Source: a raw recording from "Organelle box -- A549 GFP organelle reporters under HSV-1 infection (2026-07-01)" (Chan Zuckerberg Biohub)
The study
Live A549 human lung adenocarcinoma cells, each well carrying one GFP-tagged organelle marker, are filmed uninfected or infected with mCherry-tagged herpes simplex virus 1 (HSV-1) at MOI 3. The collection allows organelles to be compared with and without infection. For this marker there are 9 uninfected fields (well A1) and 16 infected fields (well B1).

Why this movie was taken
It is one of the uninfected control fields, not chosen for any event. Four panels show the same field: top left, GFP-tagged NPM1 (nucleolus marker), a maximum projection that may not span the whole cell depth; top right, label-free phase, one plane; bottom left, the virus's mCherry channel, one plane; bottom right, Hoechst (DNA), one plane. Spinning-disk confocal, 0.351 µm per pixel. There are 7 frames, at 0, 3, 6, 9, 12, 15 and 18 h after virus was added to the infected wells; no virus was added here. Cells can move, divide or detach unseen between frames. Fluorescence has fixed contrast and gamma 0.7, and bright parts can saturate. Bleaching, drift and focus are uncorrected. Fields of one well may overlap.

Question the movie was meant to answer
Without virus, how do the NPM1 signal, nuclei, cell shape and cell number look over 18 h, and does any of them change?

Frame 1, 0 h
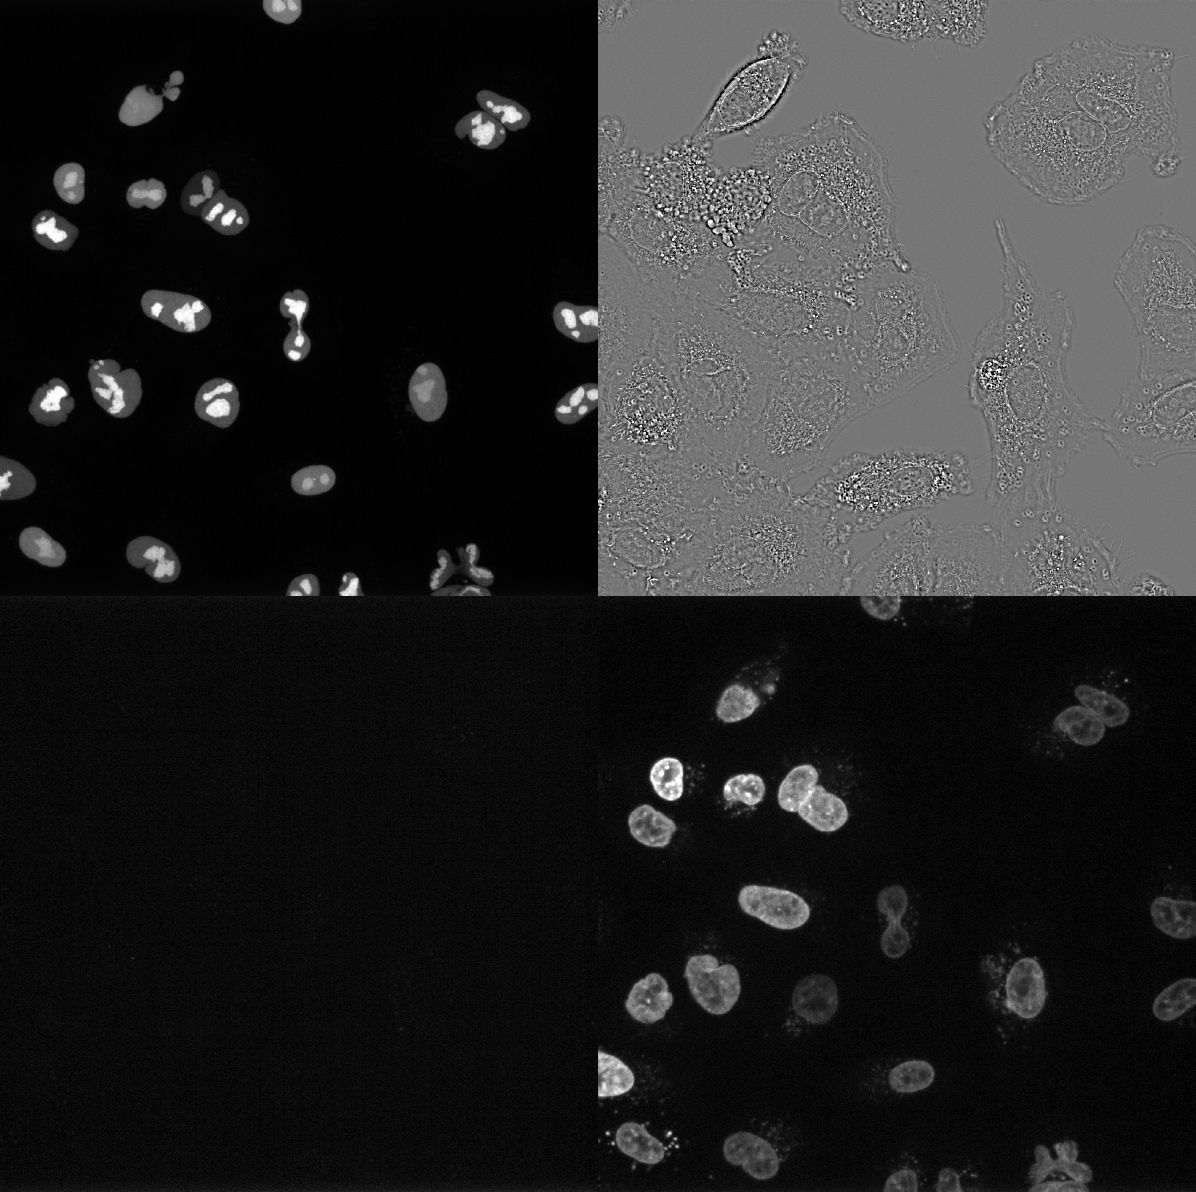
These A549 lung carcinoma cells report on the nucleolus through GFP-NPM1. From other work, NPM1 is a main scaffold of the nucleolus's granular component, where ribosomal subunits are assembled around rDNA transcription. It exchanges with the nucleoplasm and spreads into it when rRNA synthesis or nucleolar structure is disturbed. HSV-1 redistributes NPM1 and other nucleolar proteins (PMC3019417), so this virus-free field asks how much they vary on their own over 18 h.

At the start most cells are spread, adherent and in interphase, with nucleoli assembled: NPM1 fills one to several irregular bodies over a weaker nucleoplasmic pool. Nucleolar contrast differs between cells: most bodies stand several-fold above their nucleoplasm, but a minority only about twofold. Unequal expression may explain this, although the brightest bodies are partly saturated. The mCherry channel is essentially empty, as expected.

The population is already abnormal in places. At upper right two nuclei lie together with no visible border between them, either one binucleate cell or two closely joined cells. One nucleus is a dumbbell with NPM1 running through its narrow neck, perhaps left by incomplete chromosome separation, and another at the lower edge is strongly lobed. A narrow, blebbing cell at upper left has diffuse NPM1 without distinct nucleoli, plus NPM1-positive bodies outside its main nucleus; it is probably stressed or dying. Two contracted, blebbing neighbours keep their nucleoli. No cell shows clear mitotic chromosomes. These defects therefore cannot be blamed on virus.

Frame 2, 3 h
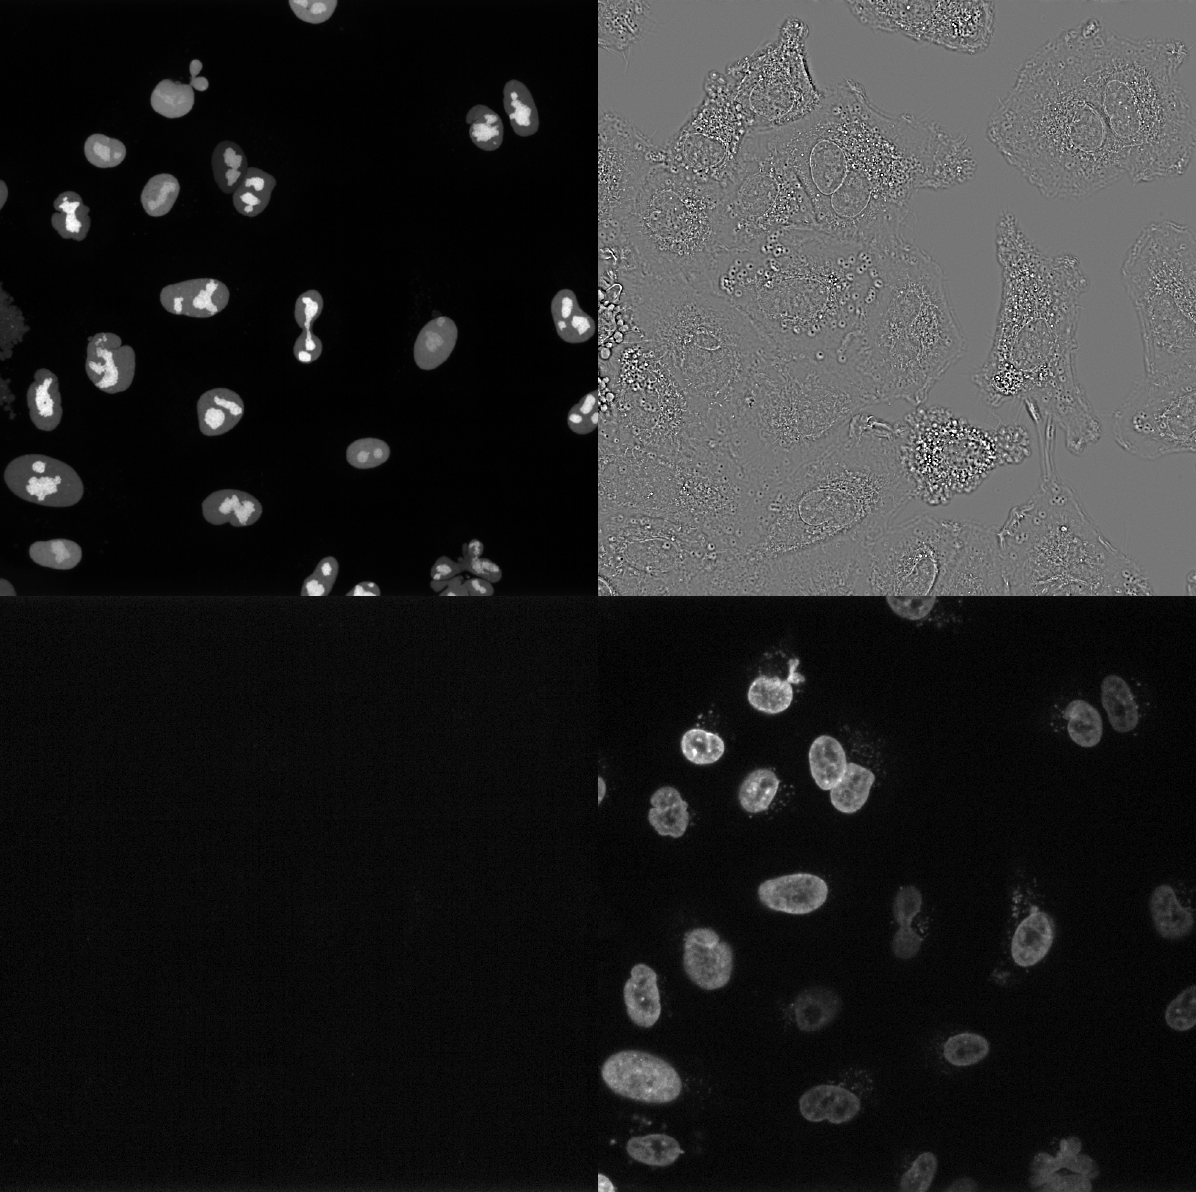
The cells crawl and reshape while their nucleoli stay assembled, so ribosome production probably continues undisturbed. Most nuclei have shifted or turned, yet many can be matched by their NPM1 pattern. In U2OS cells nucleolar NPM1 recovers from photobleaching with a half-time of about 4 s (PMC3595268), so these bodies probably persist as structures while their molecules turn over. The dumbbell nucleus keeps its NPM1-filled neck and the lobed nucleus stays lobed: these are stable interphase defects, not divisions in progress. The two upper-right nuclei have moved apart, still with no visible border between them.

The narrow, blebbing cell has spread again and a slightly denser NPM1 patch now shows within its nucleus, so my suggestion that it was dying now looks doubtful. Its two contracted neighbours have re-spread too. Hoechst marks its outlying bodies, which are probably micronuclei or nuclear lobes.

Conversely, the elongated granular cell in the lower centre has contracted and blebs, although its two nucleoli remain. At the left edge, two adjacent blebbing bodies, cut by the edge, carry weak NPM1 with no nucleus in view. They could be sisters finishing cytokinesis, or one cell in mitosis or dying. No division is clearly seen.

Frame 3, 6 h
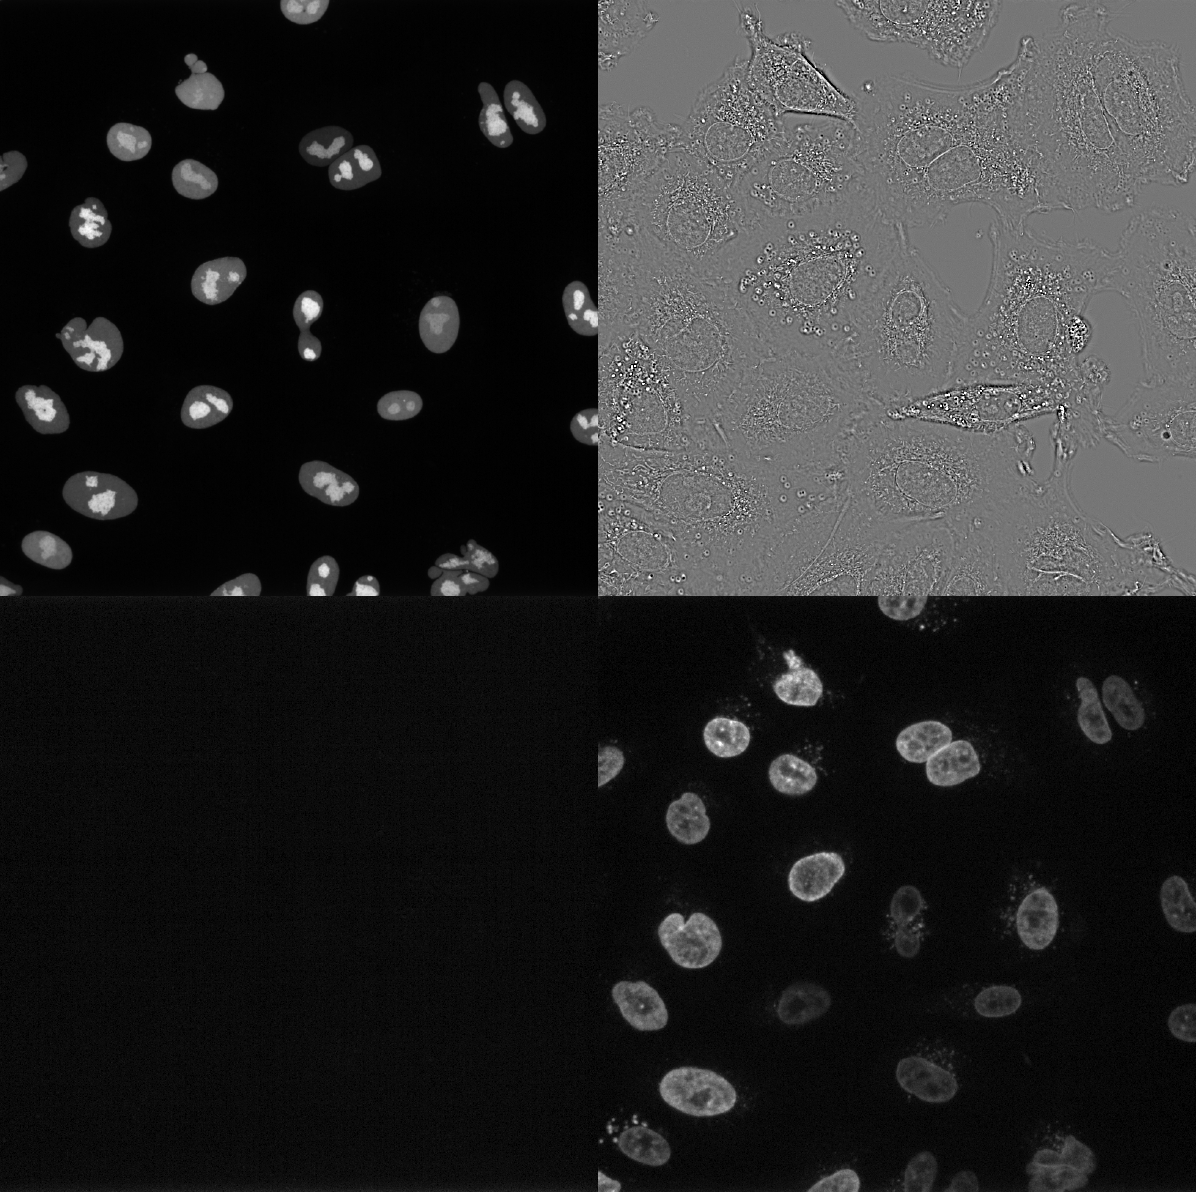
The cells keep migrating into open substrate, so cell-free area has fallen from about 28% at 0 h to about 12%, and nucleoli remain assembled but change shape. In the dumbbell nucleus, the NPM1 strand has left the neck, now only about 3.5 µm wide, leaving a compact body in each lobe while weaker nucleoplasmic signal still joins them. The strand probably thinned, broke and retracted, as expected if surface tension acts on a liquid-like nucleolus; this is not nuclear division.

Nuclear shape also varies: one elongated nucleus has rounded, and a left-hand one keeps the deep cleft it has had since the start, so that notch is a stable feature rather than a new deformation. The upper-right nuclei are close again, so their earlier separation was not progressive. Another tightly paired set has travelled together, perhaps in a binucleate cell, and its nuclei still differ about twofold in NPM1.

The contracted, blebbing cell in the lower centre has re-extended as a spindle with both nucleoli intact, so its contraction was reversible. The left-edge blebbing bodies are no longer seen, their fate unknown. No mitosis or mCherry signal is visible.

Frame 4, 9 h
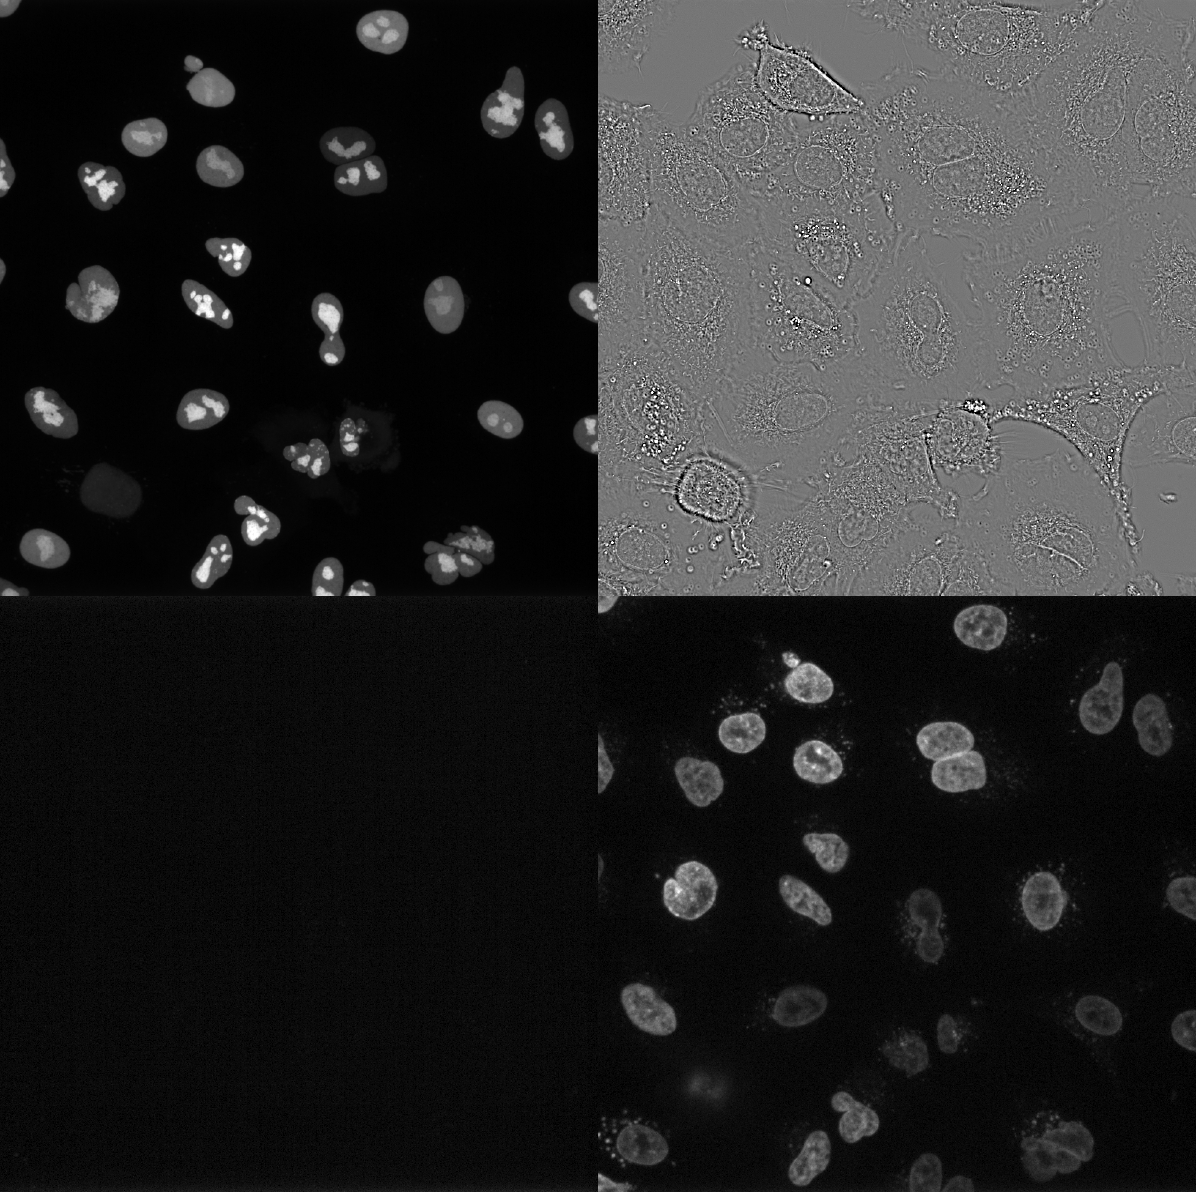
The population is now dividing, and nucleoli are taken apart and rebuilt with the cell cycle. At lower left, a cell that was flat with compact nucleoli has rounded up on retraction fibres. Its NPM1 is dim and spread throughout the cell, and its Hoechst is blurred because the chromosomes probably sit above the focal plane. It is most likely in mitosis, when, from other work, CDK1-cyclin B activity stops rDNA transcription (PMC4449194) and NPM1 disperses.

Near the lower centre, one nucleus has been replaced by two smaller, lobed ones, with small NPM1 foci beside larger bodies and faint cytoplasmic NPM1. These are probably recent daughters still re-importing NPM1 and fusing prenucleolar material. The granular central cell has also become two smaller cells with bright, compact nucleoli, and their summed Hoechst is close to the parent's; its division probably finished earlier. A similar pair near the lower edge may be a third division.

The cleft left-hand nucleus has lost nucleolar contrast, perhaps before mitosis. The dumbbell nucleus stays undivided, but NPM1 from its upper body has pushed back into the neck, with a small bead just beyond, so the gap is starting to refill. mCherry remains absent.

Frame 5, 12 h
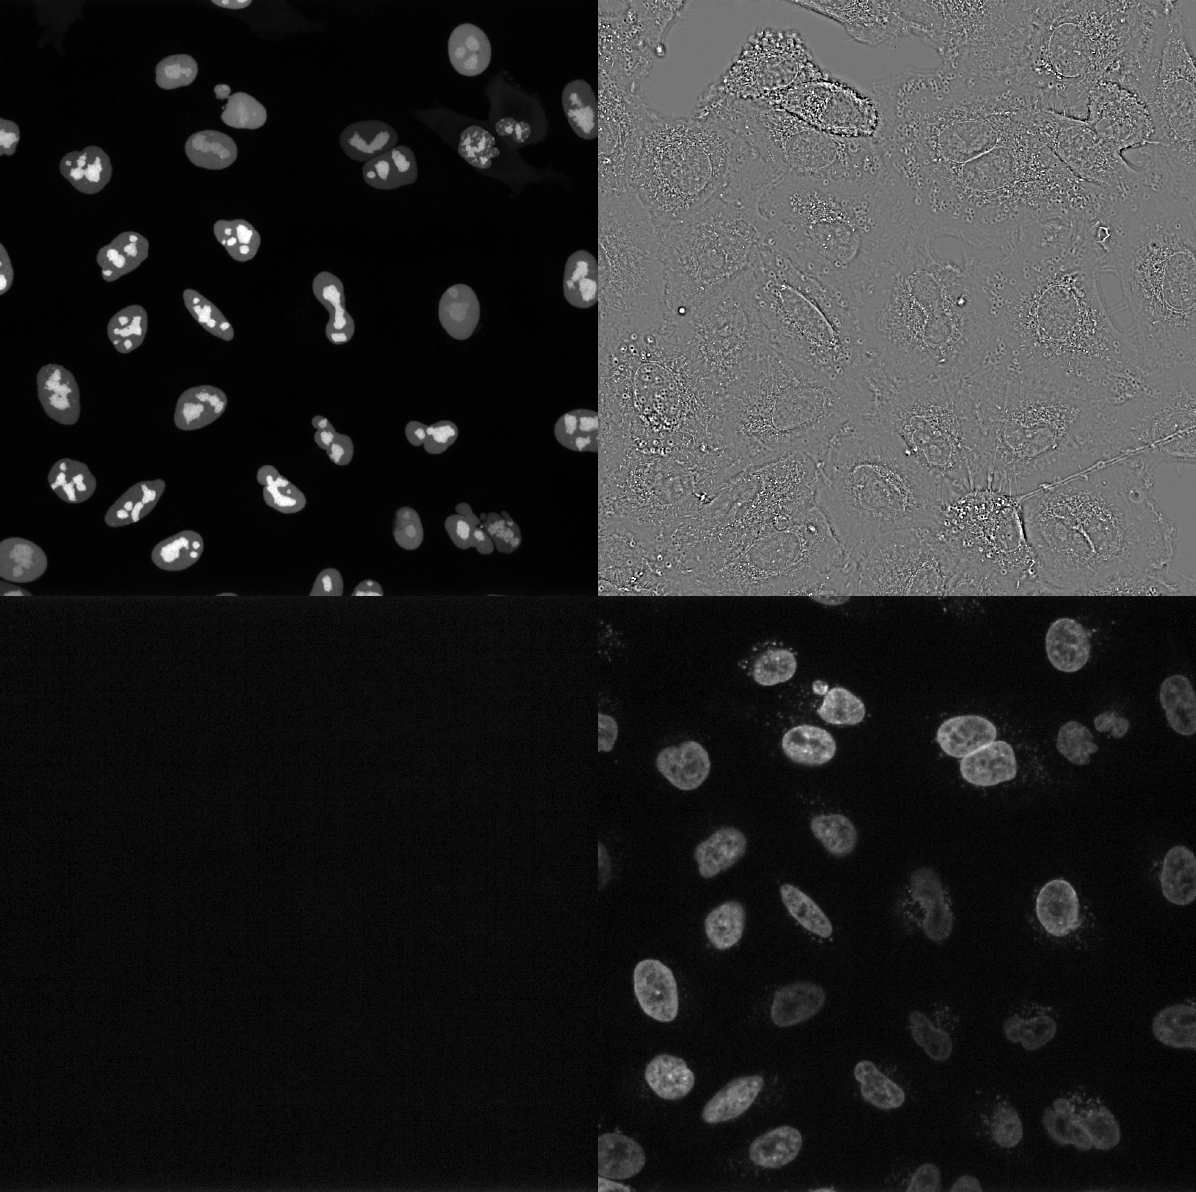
Divisions are finishing and their daughters are rebuilding nucleoli, all within one 3 h interval. The rounded cell at lower left is gone, and two nuclei near its site already hold bright, compact NPM1 bodies; their summed Hoechst matches the parent's at 6 h, supporting them as its daughters. The cleft left-hand nucleus has likewise been replaced by two smaller ones, supporting the suggestion that its loss of nucleolar contrast preceded mitosis. In the earlier lower-centre daughters, small foci have given way to fewer, larger bodies and cytoplasmic NPM1 has faded, consistent with fusion and re-import.

At upper right, one of the two adjacent nuclei has been replaced by a new pair with many small foci and cytoplasmic NPM1, while the other has probably moved aside intact, in interphase. Nuclei in one cytoplasm usually enter mitosis together, so these were more likely two joined cells than one binucleate cell. Faint cytoplasmic NPM1 in cells reaching in from the top edge hints at other recent divisions.

The dumbbell's neck has widened to nearly 7 µm and a thick NPM1 strand crosses it, so the earlier break was reversible, as expected of fusing liquid-like bodies. The spindle cell has contracted again, trailing a long fibre but keeping its nucleoli. At lower right, a clustered, multilobed set of nuclei persists, one still with fragmented NPM1, perhaps after defective division. mCherry remains absent.

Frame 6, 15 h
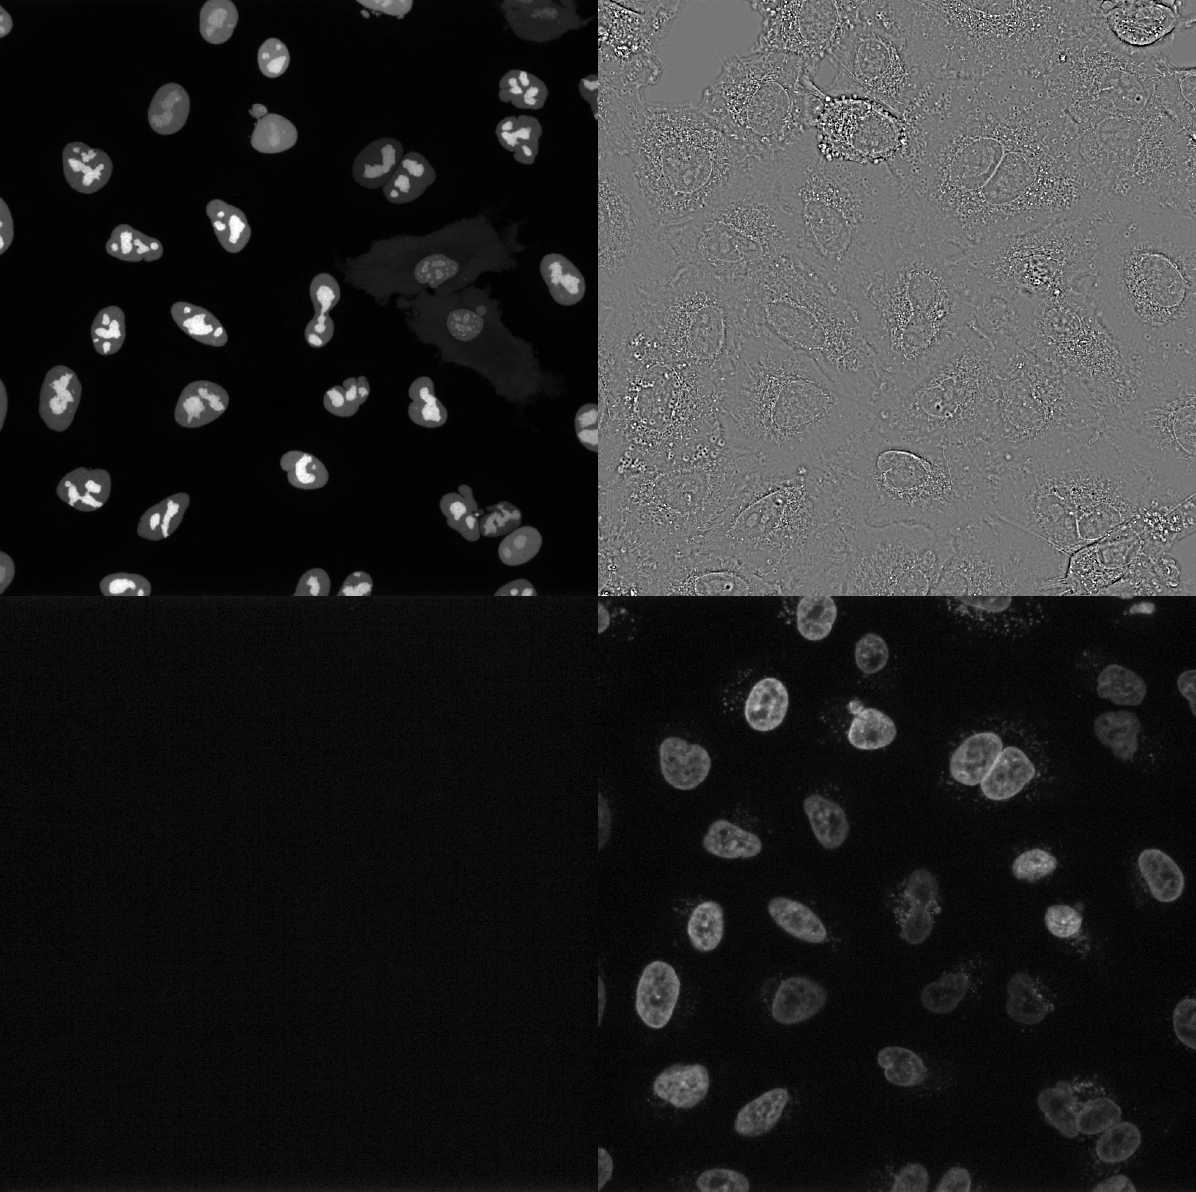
Cell division continues, and this interval catches nucleolar disassembly and rebuilding in different cells. Right of the dumbbell nucleus, a cell with weak nucleolar contrast since 0 h has been replaced by two, probably its daughters: compact, Hoechst-bright nuclei hold small NPM1 foci while much NPM1 remains cytoplasmic. They are probably in very early G1, still importing NPM1. A small body beside the lower daughter nucleus may be a micronucleus from a lagging chromosome.

At the upper-right edge, a cell still rounded has two condensed Hoechst masses, one cut by the edge, with thin dark clefts in the NPM1-filled cytoplasm between them. It is probably in late anaphase or telophase with cytokinesis under way, the clearest mitotic chromosomes so far. NPM1 is spread through the cytoplasm but brighter over both masses; in human cells some of it coats mitotic chromosomes (PMC4032110), and early re-import could add to this. The upper-right daughters from 12 h now have fewer, larger NPM1 bodies and little cytoplasmic NPM1, so this last stage of rebuilding took at most 3 h.

The dumbbell's neck has narrowed to about 5.5 µm, with its NPM1 strand thinner and beaded but intact. The spindle cell has probably moved about 40 µm, past the multilobed nuclei to their other side. mCherry remains absent, so this turnover is virus-independent.

